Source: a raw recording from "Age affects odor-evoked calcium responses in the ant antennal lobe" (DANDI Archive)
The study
The authors image odour-evoked calcium signals in the antennal lobe of living clonal raider ants (Ooceraea biroi), about two weeks or two months old, to ask whether odour coding differs with age. Ants received five general odorants, two alarm pheromones or paraffin oil solvent; odours were at 3% or 48%.

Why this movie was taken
It is one trial of that collection: an 18-day-old worker given 48% propionic acid, a general odorant, triggered from 2.4 to 7.4 s. GCaMP6s in Orco-positive olfactory sensory neurons reports calcium in their axons in the glomeruli (two-photon). Right antennal lobe; up is lateral, right is anterior. Top row: mean of 4 planes 25-70 µm deep; bottom row: mean of 4 planes 85-130 µm deep. Left: fluorescence, contrast set separately for each row. Right: dF/F against the first 3 volumes (dark grey no change, brighter a rise, black a fall). 40 volumes, 1.21 s apart, 0 to 47.18 s; 0.385 µm per pixel. Only 8 of 33 planes are used, so some glomeruli are missed. Planes are aligned in x and y only: depth shifts can cause flicker or lobe-wide mottling, and bleaching (uncorrected) slow dimming.

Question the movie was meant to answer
Does calcium in the glomeruli change around the propionic acid stimulus, and if so where, when and for how long?

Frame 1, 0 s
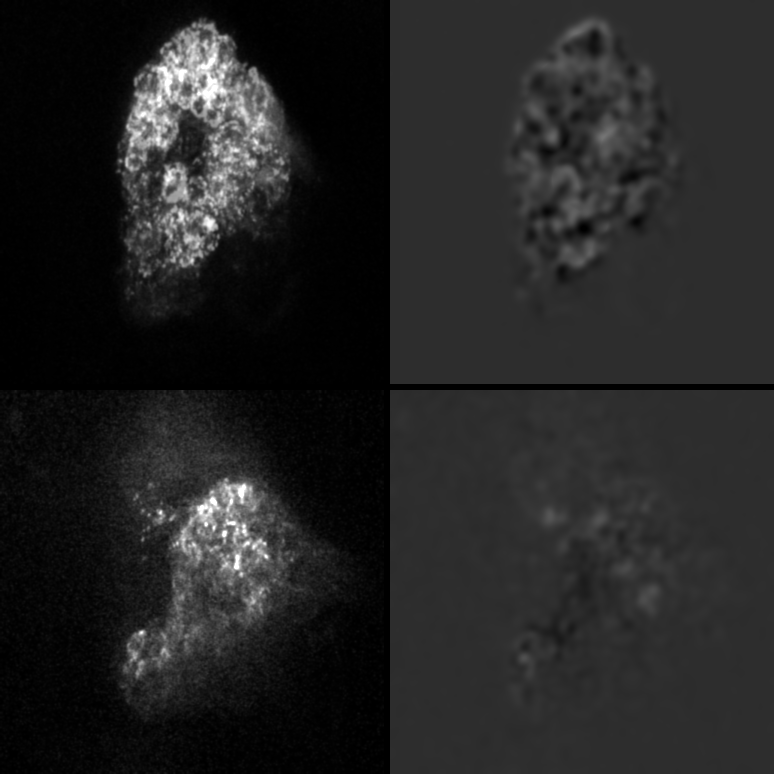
The Orco-positive olfactory sensory neurons of this ant send their axons from the antenna into the antennal lobe, where they end in glomeruli. In insects generally, neurons sharing a receptor converge on the same glomerulus, so an odour becomes a spatial pattern of active glomeruli. Spikes open calcium channels in the axon terminals, driving transmitter release onto projection neurons and local interneurons; GCaMP6s reports that presynaptic calcium, so the downstream cells are not seen.

Propionic acid will test which terminals respond, and for how long. In other insects, acids are detected largely by ionotropic receptors that do not need Orco, so the labelled response may be sparse, though 48% is a strong dose.

At 0 s the lobe is at rest, 2.4 s before the trigger. In the shallower planes, terminals pack small, rim-bright glomeruli around a dark core that is probably neuropil or tract with few labelled axons. Deeper, they form a central cluster and a smaller medial-posterior group. This resting fluorescence reflects reporter amount and axon density as well as calcium. The fine bright-and-dark dF/F mottling spans the shallow lobe without singling out a glomerulus; because this volume belongs to its own baseline, slight depth shifts explain it better than activity.

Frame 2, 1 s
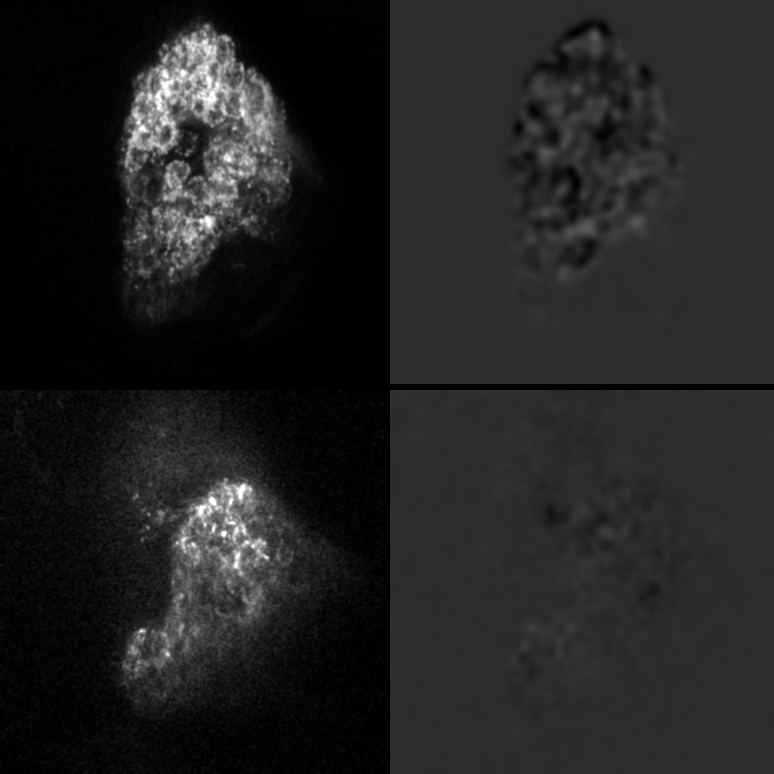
The sensory terminals are still at rest, with the odour trigger more than a second away, and no glomerulus shows a convincing calcium change. What differs is which slice of the lobe is being sampled. In the shallower planes, the glomeruli around the dark core show altered outlines, and a rounded one just medial to the core looks reshaped, as expected if the tissue moved slightly in depth, probably with the ant's own body or brain movements.

The dF/F pattern agrees: several patches that were bright at 0 s are now dark, including the rim of that glomerulus, and the bright and dark patches form rims and fragments rather than filling whole glomeruli. Because axons converging on one glomerulus probably share a receptor, odour drive should raise much of it together. The deeper clusters stay nearly flat. Spontaneous firing cannot be excluded, but a real response must outlast and exceed this flicker.

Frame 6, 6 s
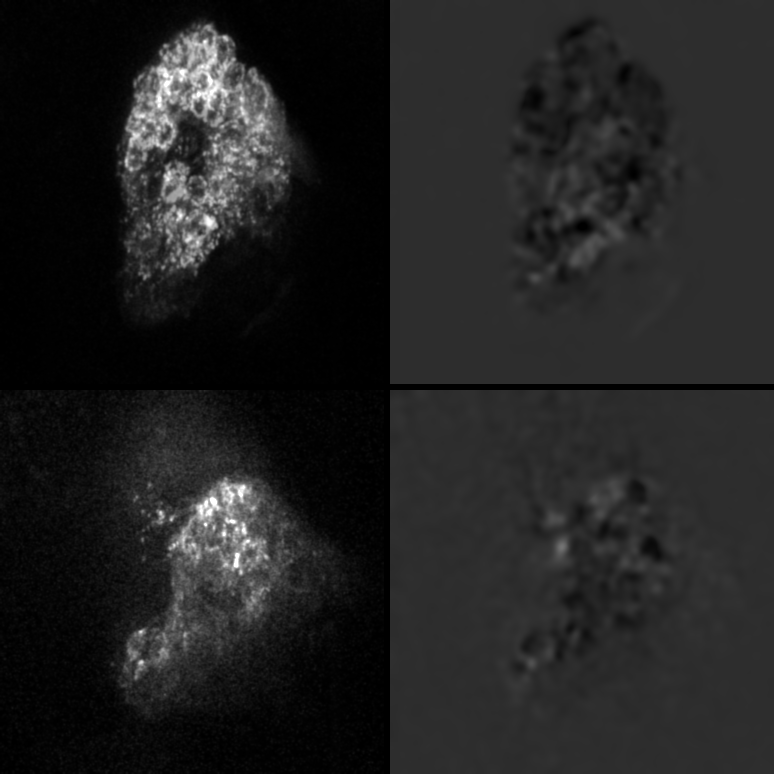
No glomerulus shows a clear calcium rise, although the odour trigger has now been on for about 3.6 s. In a 3-hexanone trial from this same ant, the deeper terminals roughly double their signal within 2.4 s of the trigger, so neither slow delivery nor a faulty reporter readily explains the silence; a broad, strong Orco-dependent response to the acid is unlikely in these planes.

Two brief changes come during the odour. At 5 s the deeper clusters brighten by about 5% on average, with rises and falls striped side by side in the medial-posterior glomeruli, and by 6 s they are back near baseline. A one-volume rise of this size, in such a pattern, fits movement better than firing. At 6 s terminals at the medial-anterior edge of the shallower lobe are raised; one volume earlier the raised patch lay further anterior along that edge, and the same region flickered before the odour. Glomerular outlines have changed again too, with several lateral glomeruli showing sharper rims, so tissue movement in depth is the more likely cause here as well; the ant may be reacting to the acid, but that is a guess.

The deeper clusters also carry small bright spots at the central cluster's posterior border. Dark patches could reflect reduced firing or presynaptic inhibition, but are too fragmented to show it.

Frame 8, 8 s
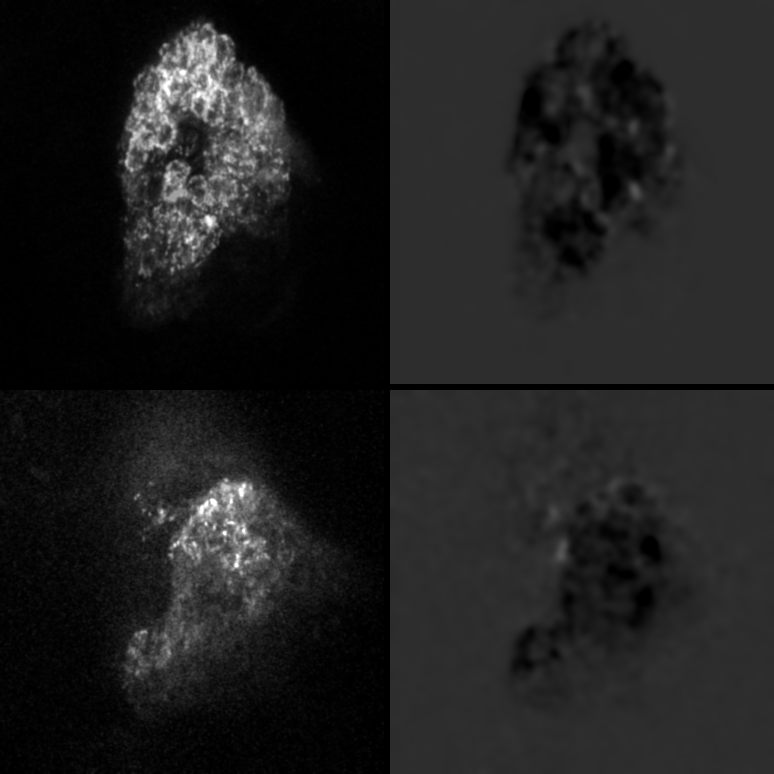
The odour valve closed about a second ago, and the Orco-positive terminals still show no glomerular rise. Instead, their fluorescence falls broadly in both depth ranges. The raised medial-anterior terminals seen at 6 s were already gone at 7 s, and that region is now dark, so it was not a sustained response.

The fall was visible by 7 s, as the odour pulse ended, and has deepened along the posterior-lateral edge, anterior to the dark core and across the medial lobe. The deeper central and medial-posterior clusters also dim. Less spontaneous firing, or presynaptic inhibition by local interneurons, could lower terminal calcium this way. But the lateral rims have blurred and the fall follows irregular patches rather than whole glomeruli, so depth movement, with some bleaching, remains at least as likely. Small bright spots persist at the deeper cluster's posterior border, probably a displaced edge. Whether the fall recovers will help: bleaching should not reverse, whereas inhibition or movement could.

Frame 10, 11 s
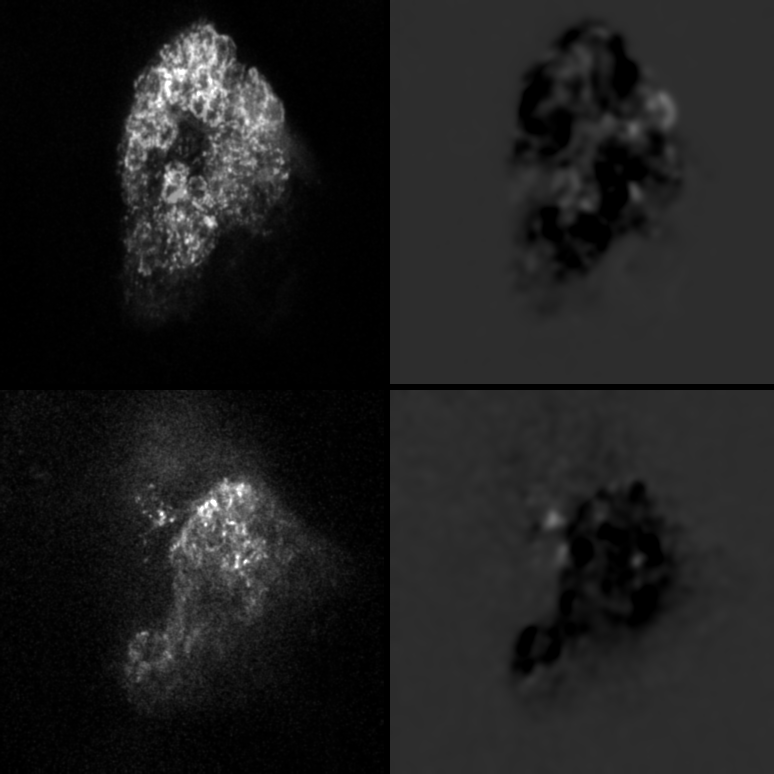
The Orco-positive terminals keep losing signal after the valve has closed, while a small group of them brightens against this trend. At the anterior-lateral edge of the shallower lobe, a rim-shaped rise appears at 10 s and persists at 11 s, reaching about 30% above baseline, with a compact second rise just beside it. This is the best candidate so far for a delayed response or rebound, since labelled axons mark the glomerular rim. Still, the same edge dimmed at 7 s, and neighbouring outlines sharpen as it brightens, so movement in depth could have carried it out of the sampled planes and back. In a repeat propionic acid trial from this ant, the corresponding edge dimmed instead, which also weakens the link to the odour.

The fall deepens around the dark core, in the medial lobe and through most of the deeper clusters, tracing a ring in the medial-posterior glomerulus. Steady bleaching alone poorly explains its onset near 7 s. Losses outweighing gains at both depths fit reduced firing or presynaptic inhibition, perhaps triggered by the acid, but movement remains possible. The puncta posterior to the deeper central cluster brighten gradually, probably through displacement, though local calcium cannot be excluded.

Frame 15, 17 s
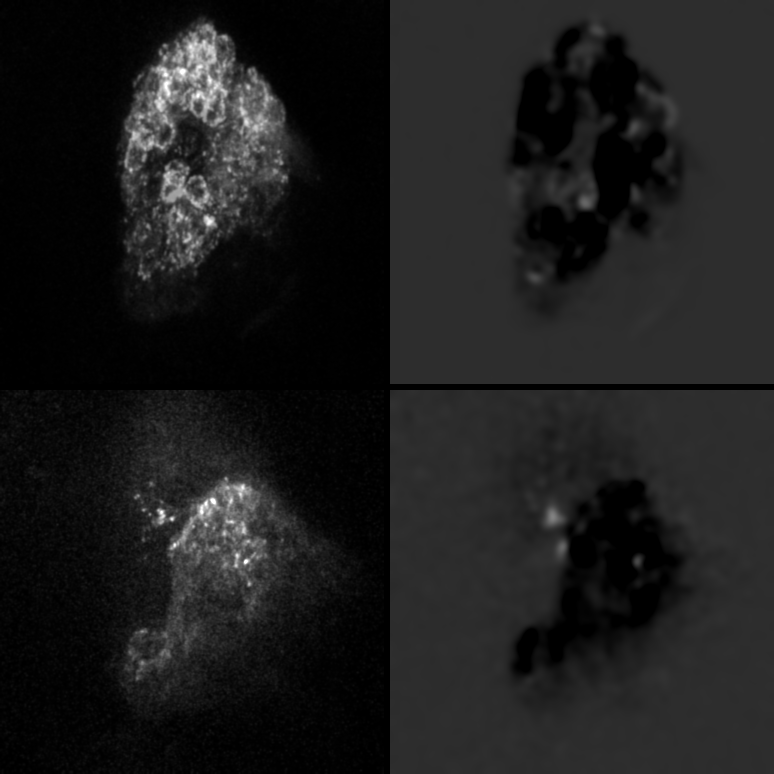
The Orco-positive terminals show no recovery almost 10 s after the valve closed: the fall deepens gradually and spreads. Dark patches merge along the posterior-lateral lobe and anterior to the dark core, and the deeper central cluster is now dark almost throughout. Inhibition can outlast an odour, and some acid may linger, but a loss still growing this late looks less like inhibition evoked by the pulse alone and more like lasting displacement plus bleaching.

The glomeruli support displacement. Lateral and medial to the core, several now stand out as crisp rings, as if their axon-rich rims had moved into the sampled planes; the small rise medial to the core falls on one such rim. The anterior-lateral candidate has faded to a weaker arc, so it never developed into a strong response, though a slowly decaying calcium signal remains possible. The puncta posterior to the deeper cluster stay raised, without a brief transient. A small rise at the medial-posterior tip has only just become distinct, too recently to interpret.

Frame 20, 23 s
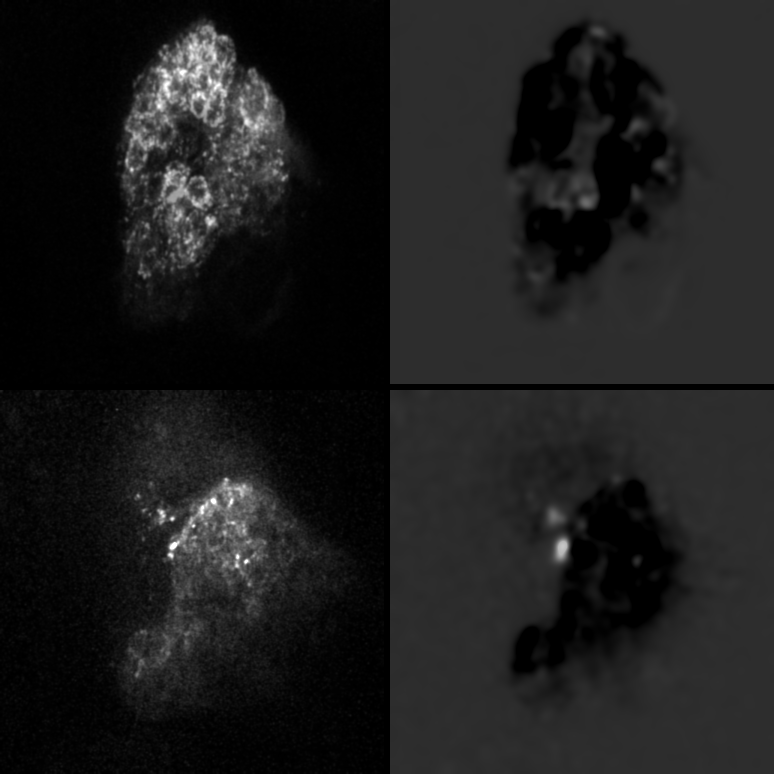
The Orco-positive terminals remain dimmed 16 s after the valve closed, with little further change across most of both depth ranges, and no whole glomerulus switches on. The one distinct event is focal: at the posterior border of the deeper central cluster, a compact spot brightens sharply at 18 s to nearly three times its resting level, gains a little more, then holds through 23 s. A cluster of varicosities on a few axons could load with calcium this way. The same place had brightened briefly and more weakly at 6 s, during the odour, but the large rise comes more than 10 s after the odour ended, and its plateau does not suit a simple evoked response.

The neighbouring, more lateral puncta dip at 19 s and return to about their earlier level by 22 s, so the two are not rising together. Meanwhile the cluster's bright border sharpens and the medial-posterior glomerulus loses its ring outline, as expected if the tissue is still shifting in depth; displacement therefore probably explains the spot. In the shallower lobe, the anterior-lateral arc is back near baseline by 22 s and the medial-posterior tip rise has weakened, so neither became a sustained response.

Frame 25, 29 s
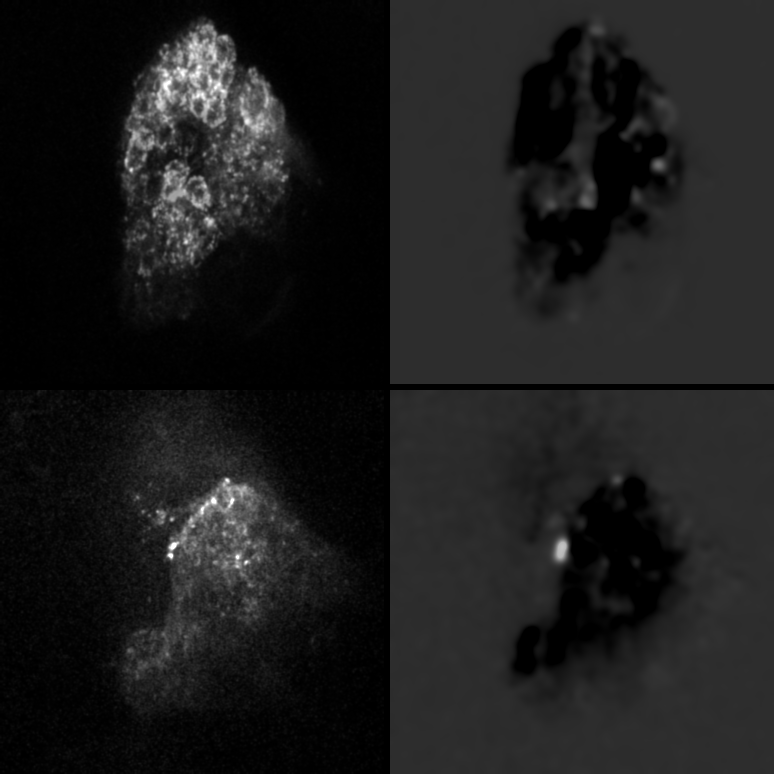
The Orco-positive terminals settle into a plateau: more than 20 s after the valve closed, the shallower fall neither recovers nor clearly spreads, the deeper one sinks only slightly, and no whole glomerulus switches on. Evoked inhibition would probably have begun to lift by now, so a lasting shift in depth, with some bleaching, still explains the fall better, though a long-lasting drop in firing cannot be excluded.

A new focal rise stands out near the anterior margin of the shallower lobe. Only faintly raised at 23 s, this spot jumps at 28 s to nearly twice its resting level and holds at 29 s. It is smaller than a glomerulus and begins about 15 to 20 s after the odour ended, so a bright axon segment moving into the sampled planes is likelier than an evoked response, though late local calcium is possible.

The more lateral puncta posterior to the deeper central cluster are raised at 23 and 24 s, weaker at 25 and 27 s, up at 28 s and nearly gone at 29 s. The faint rise at the shallow lobe's medial-posterior tip waxes and wanes at roughly the same times, which fits small movements of the whole lobe, although shared input is possible. The compact spot beside the puncta holds through these swings.

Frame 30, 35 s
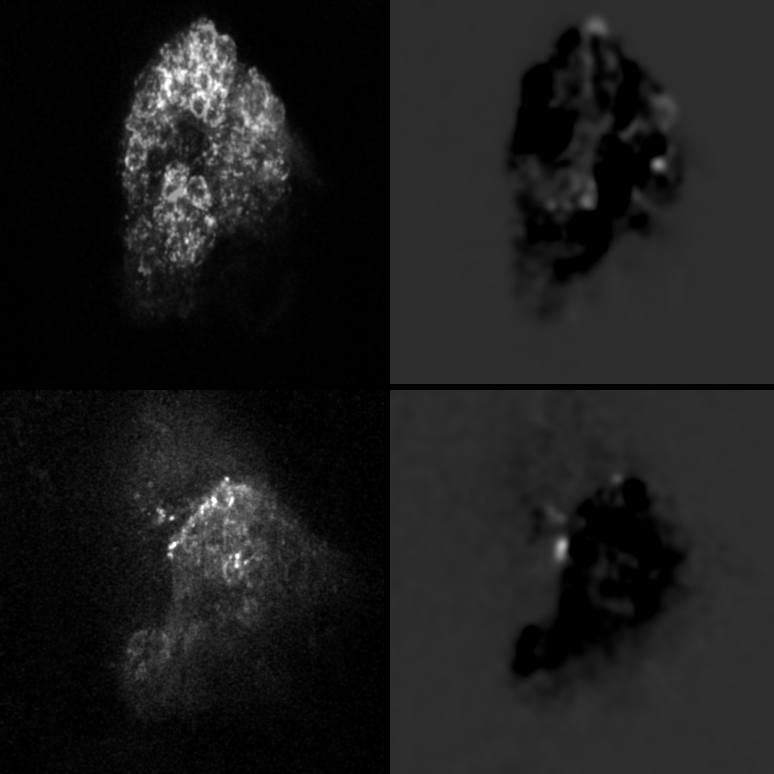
The deeper Orco-positive terminals stay dim through 35 s, nearly 28 s after the valve closed, while the shallower ones begin a slight, uneven recovery; no whole glomerulus switches on. Around the medial and lateral shallow glomeruli the fall becomes patchier, while in the deeper medial-posterior glomeruli the dark patches join up. Inhibition lifting across the lobe would probably raise terminals more evenly, so further small depth shifts explain this mixture better, although uneven recovery of firing is possible. The focal spot at the shallow lobe's anterior margin strengthens a little more by 31 s and then holds, far outlasting a brief burst of firing.

The compact spot at the deeper cluster's posterior border, steady until about 31 s, now slowly weakens and shrinks but remains raised. GCaMP6s fluorescence usually falls within a few seconds once firing stops, so this drawn-out fade suggests a bright varicosity drifting out of the sampled planes or bleaching, or calcium declining very slowly. The more lateral puncta return at 30 to 31 s, weaken at 33 s, recover at 34 s and fade again: continued flicker, with no link to the odour.

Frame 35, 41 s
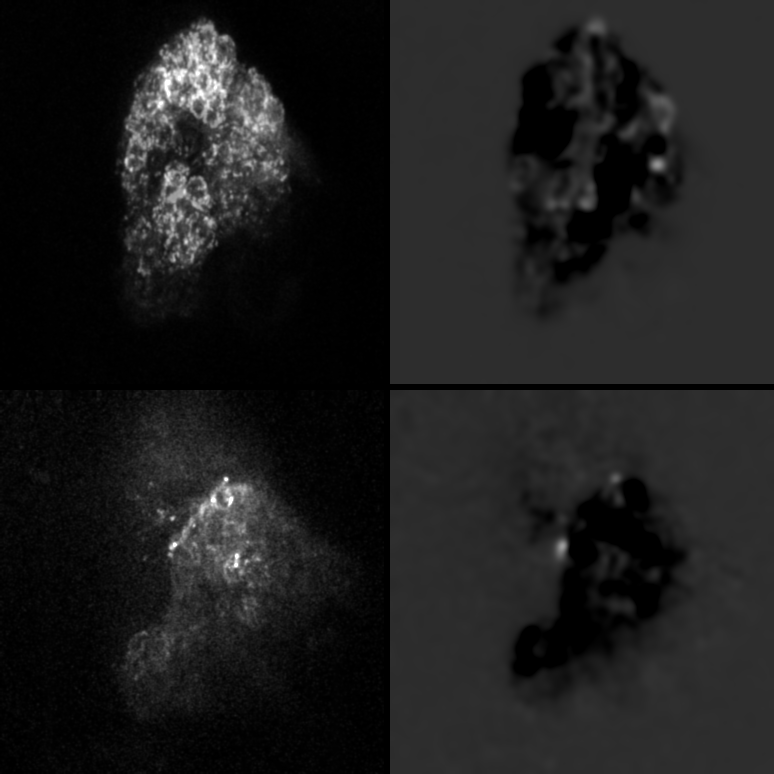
The Orco-positive terminals stay dim overall, but a brief event passes through both depth ranges at 38 s, about 30 s after the odour valve closed. Glomeruli medial to the dark core brighten, with patches further medial and posterior, and the deeper clusters become patchily less dark. By 41 s the glomeruli beside the core and the deeper clusters have fallen back, while the shallow lobe as a whole keeps its gain, continuing its slow partial recovery. A synchronous spontaneous burst, decaying at GCaMP6s speed, could add such a peak. But the patches cut across glomeruli and appear at both depths in one volume, so a small movement that brings brighter axons into the sampled planes is more likely.

The compact spot at the deeper cluster's posterior border shares the 38 s event: it regains its earlier plateau in that volume, then drops to roughly half that rise by 40 to 41 s, while the puncta beside it fall below baseline. Further displacement shows at the deeper cluster's lateral border, where one glomerulus becomes a crisper ring although its centre stays below baseline. The anterior-lateral arc of the shallow lobe strengthens modestly again; returning this late, it weakens the case for a decaying odour response there. The focal anterior spot holds.

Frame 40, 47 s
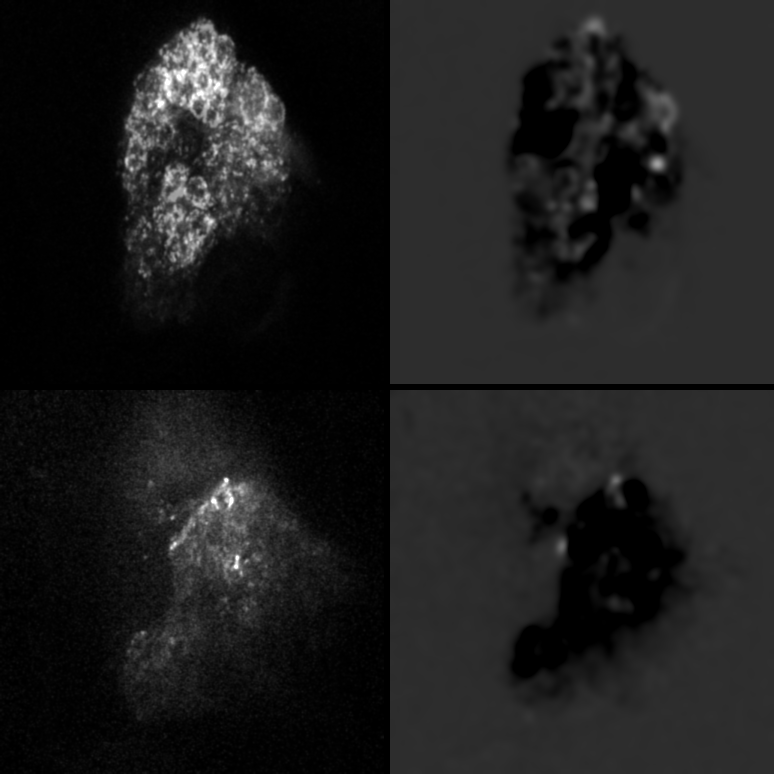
The two depth ranges end the recording differently, about 40 s after the odour valve closed, with no glomerulus showing a convincing response to propionic acid. The shallower Orco-positive terminals have partly recovered, from about 27% below baseline at 27 s to 17% below now: lateral glomeruli are nearly back, while the posterior-lateral ones stay about 35% down. The deeper terminals have kept sinking, to nearly 40% below. Bleaching cannot reverse, and odour-evoked inhibition would probably not lift so unequally, so displacement in depth with some bleaching explains the fall best, though a prolonged drop in firing at some terminals remains possible.

The compact spot at the deeper cluster's posterior border weakens markedly by 47 s, while the neighbouring puncta stay below baseline. The border itself sharpens into a continuous line and the lateral ring narrows to two bright spots, so axons are probably still shifting through the sampled planes. In the shallow medial lobe, a strip brightens, peaks at 45 s, dims and returns, which is flicker; the anterior-lateral rim and anterior spot persist.

A sparse acid response would fit Orco-independent detection, as known in other insects; in flies, Orco-positive neurons of one sensillum type respond only weakly to propionic acid (PMC9020824). Unsampled glomeruli or weak signals hidden by movement cannot be excluded.

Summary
Orco-positive olfactory sensory neurons carry odour signals from the antenna to antennal lobe glomeruli, where presynaptic calcium, reported by GCaMP6s, drives transmitter release. At rest (0-1 s), terminals outlined small glomeruli around a sparsely labelled core, with deeper central and medial-posterior clusters; dF/F already flickered in the shallower planes. During the odour (2.4-7.4 s), no whole glomerulus lit up; the deeper clusters brightened by about 5% for one volume at 5 s, and a medial-anterior patch raised at 6 s was largely gone by 7 s. Terminal fluorescence then fell at both depths, visibly by 7 s and mostly by about 17 s. The shallower terminals reached about 27% below baseline near 27 s and partly recovered to 17% below by 47 s; the deeper ones kept sinking, to nearly 40% below. Small rises broke the trend: an anterior-lateral rim from 10 s, a compact spot at the deeper cluster's posterior border, sharply brighter from 18 s, an anterior spot that jumped at 28 s and stayed, and a patchy brightening at 38 s. Changing glomerular outlines suggest movement in depth, with some bleaching, explains most of this, although reduced firing or presynaptic inhibition remains possible.

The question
The movie answers this only partly. Fluorescence changed around the stimulus, but no convincing propionic acid response appeared in the sampled glomeruli. The 5 and 6 s rises were brief, in striped patterns or in a region that had flickered before the odour. The clearest change, the fall, began near 7 s as the pulse ended and spanned both depths. It crossed glomerular boundaries while outlines shifted, so it cannot be read as a calcium decrease. Nor is it specific to the acid: a similar fall, over similar times, occurred in a second acid trial of this ant, in two other ants given the acid and in an older ant given 3% ethanol. The anterior-lateral rim began after the odour, peaked about 30% above baseline, was gone by 22 s and returned after 35 s, while the corresponding edge dimmed in the repeat trial, so its link is doubtful. The preparation could have shown a strong response: 3-hexanone in this ant roughly tripled the deeper signal. A strong, widespread excitatory response to the acid is therefore unlikely here; sparse, weak or unsampled responses are not excluded, and one small patch medial to the core, probably at the detector's ceiling, could hide a rise.

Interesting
1. Labelled axons mark glomerular rims, leaving dim centres (clearest at 17 s). Sensory axons probably occupy an outer shell, as in honeybees, where labelled axons branch mainly in the outer regions of glomeruli (PMC4148592), leaving centres to other neurites. Fairly confident. Test: co-label sensory axons, projection neurons and synapses in fixed lobes.

2. The fall begins near odour offset here, and at similar times in trials with another odour and dose. A shared cause, such as tissue drift, bleaching or the ant's reaction to the valve or air, is more likely than inhibition evoked by the acid. Moderate confidence that it is not acid-specific, low in the cause. Test: run solvent and no-valve trials with a calcium-insensitive marker and three-dimensional registration; if an odour-dependent part survives, block GABA receptors.

3. As the deeper cluster dims, its posterior-lateral border becomes a bright continuous line (35-47 s), with the compact spot at its posterior end. This may be a superficial axon bundle with varicosities entering the plane; local calcium is less likely, and the corresponding place darkened in the repeat trial. Moderate confidence in displacement, low in axon identity. Test: trace sparsely labelled axons and image this border rapidly in all planes.

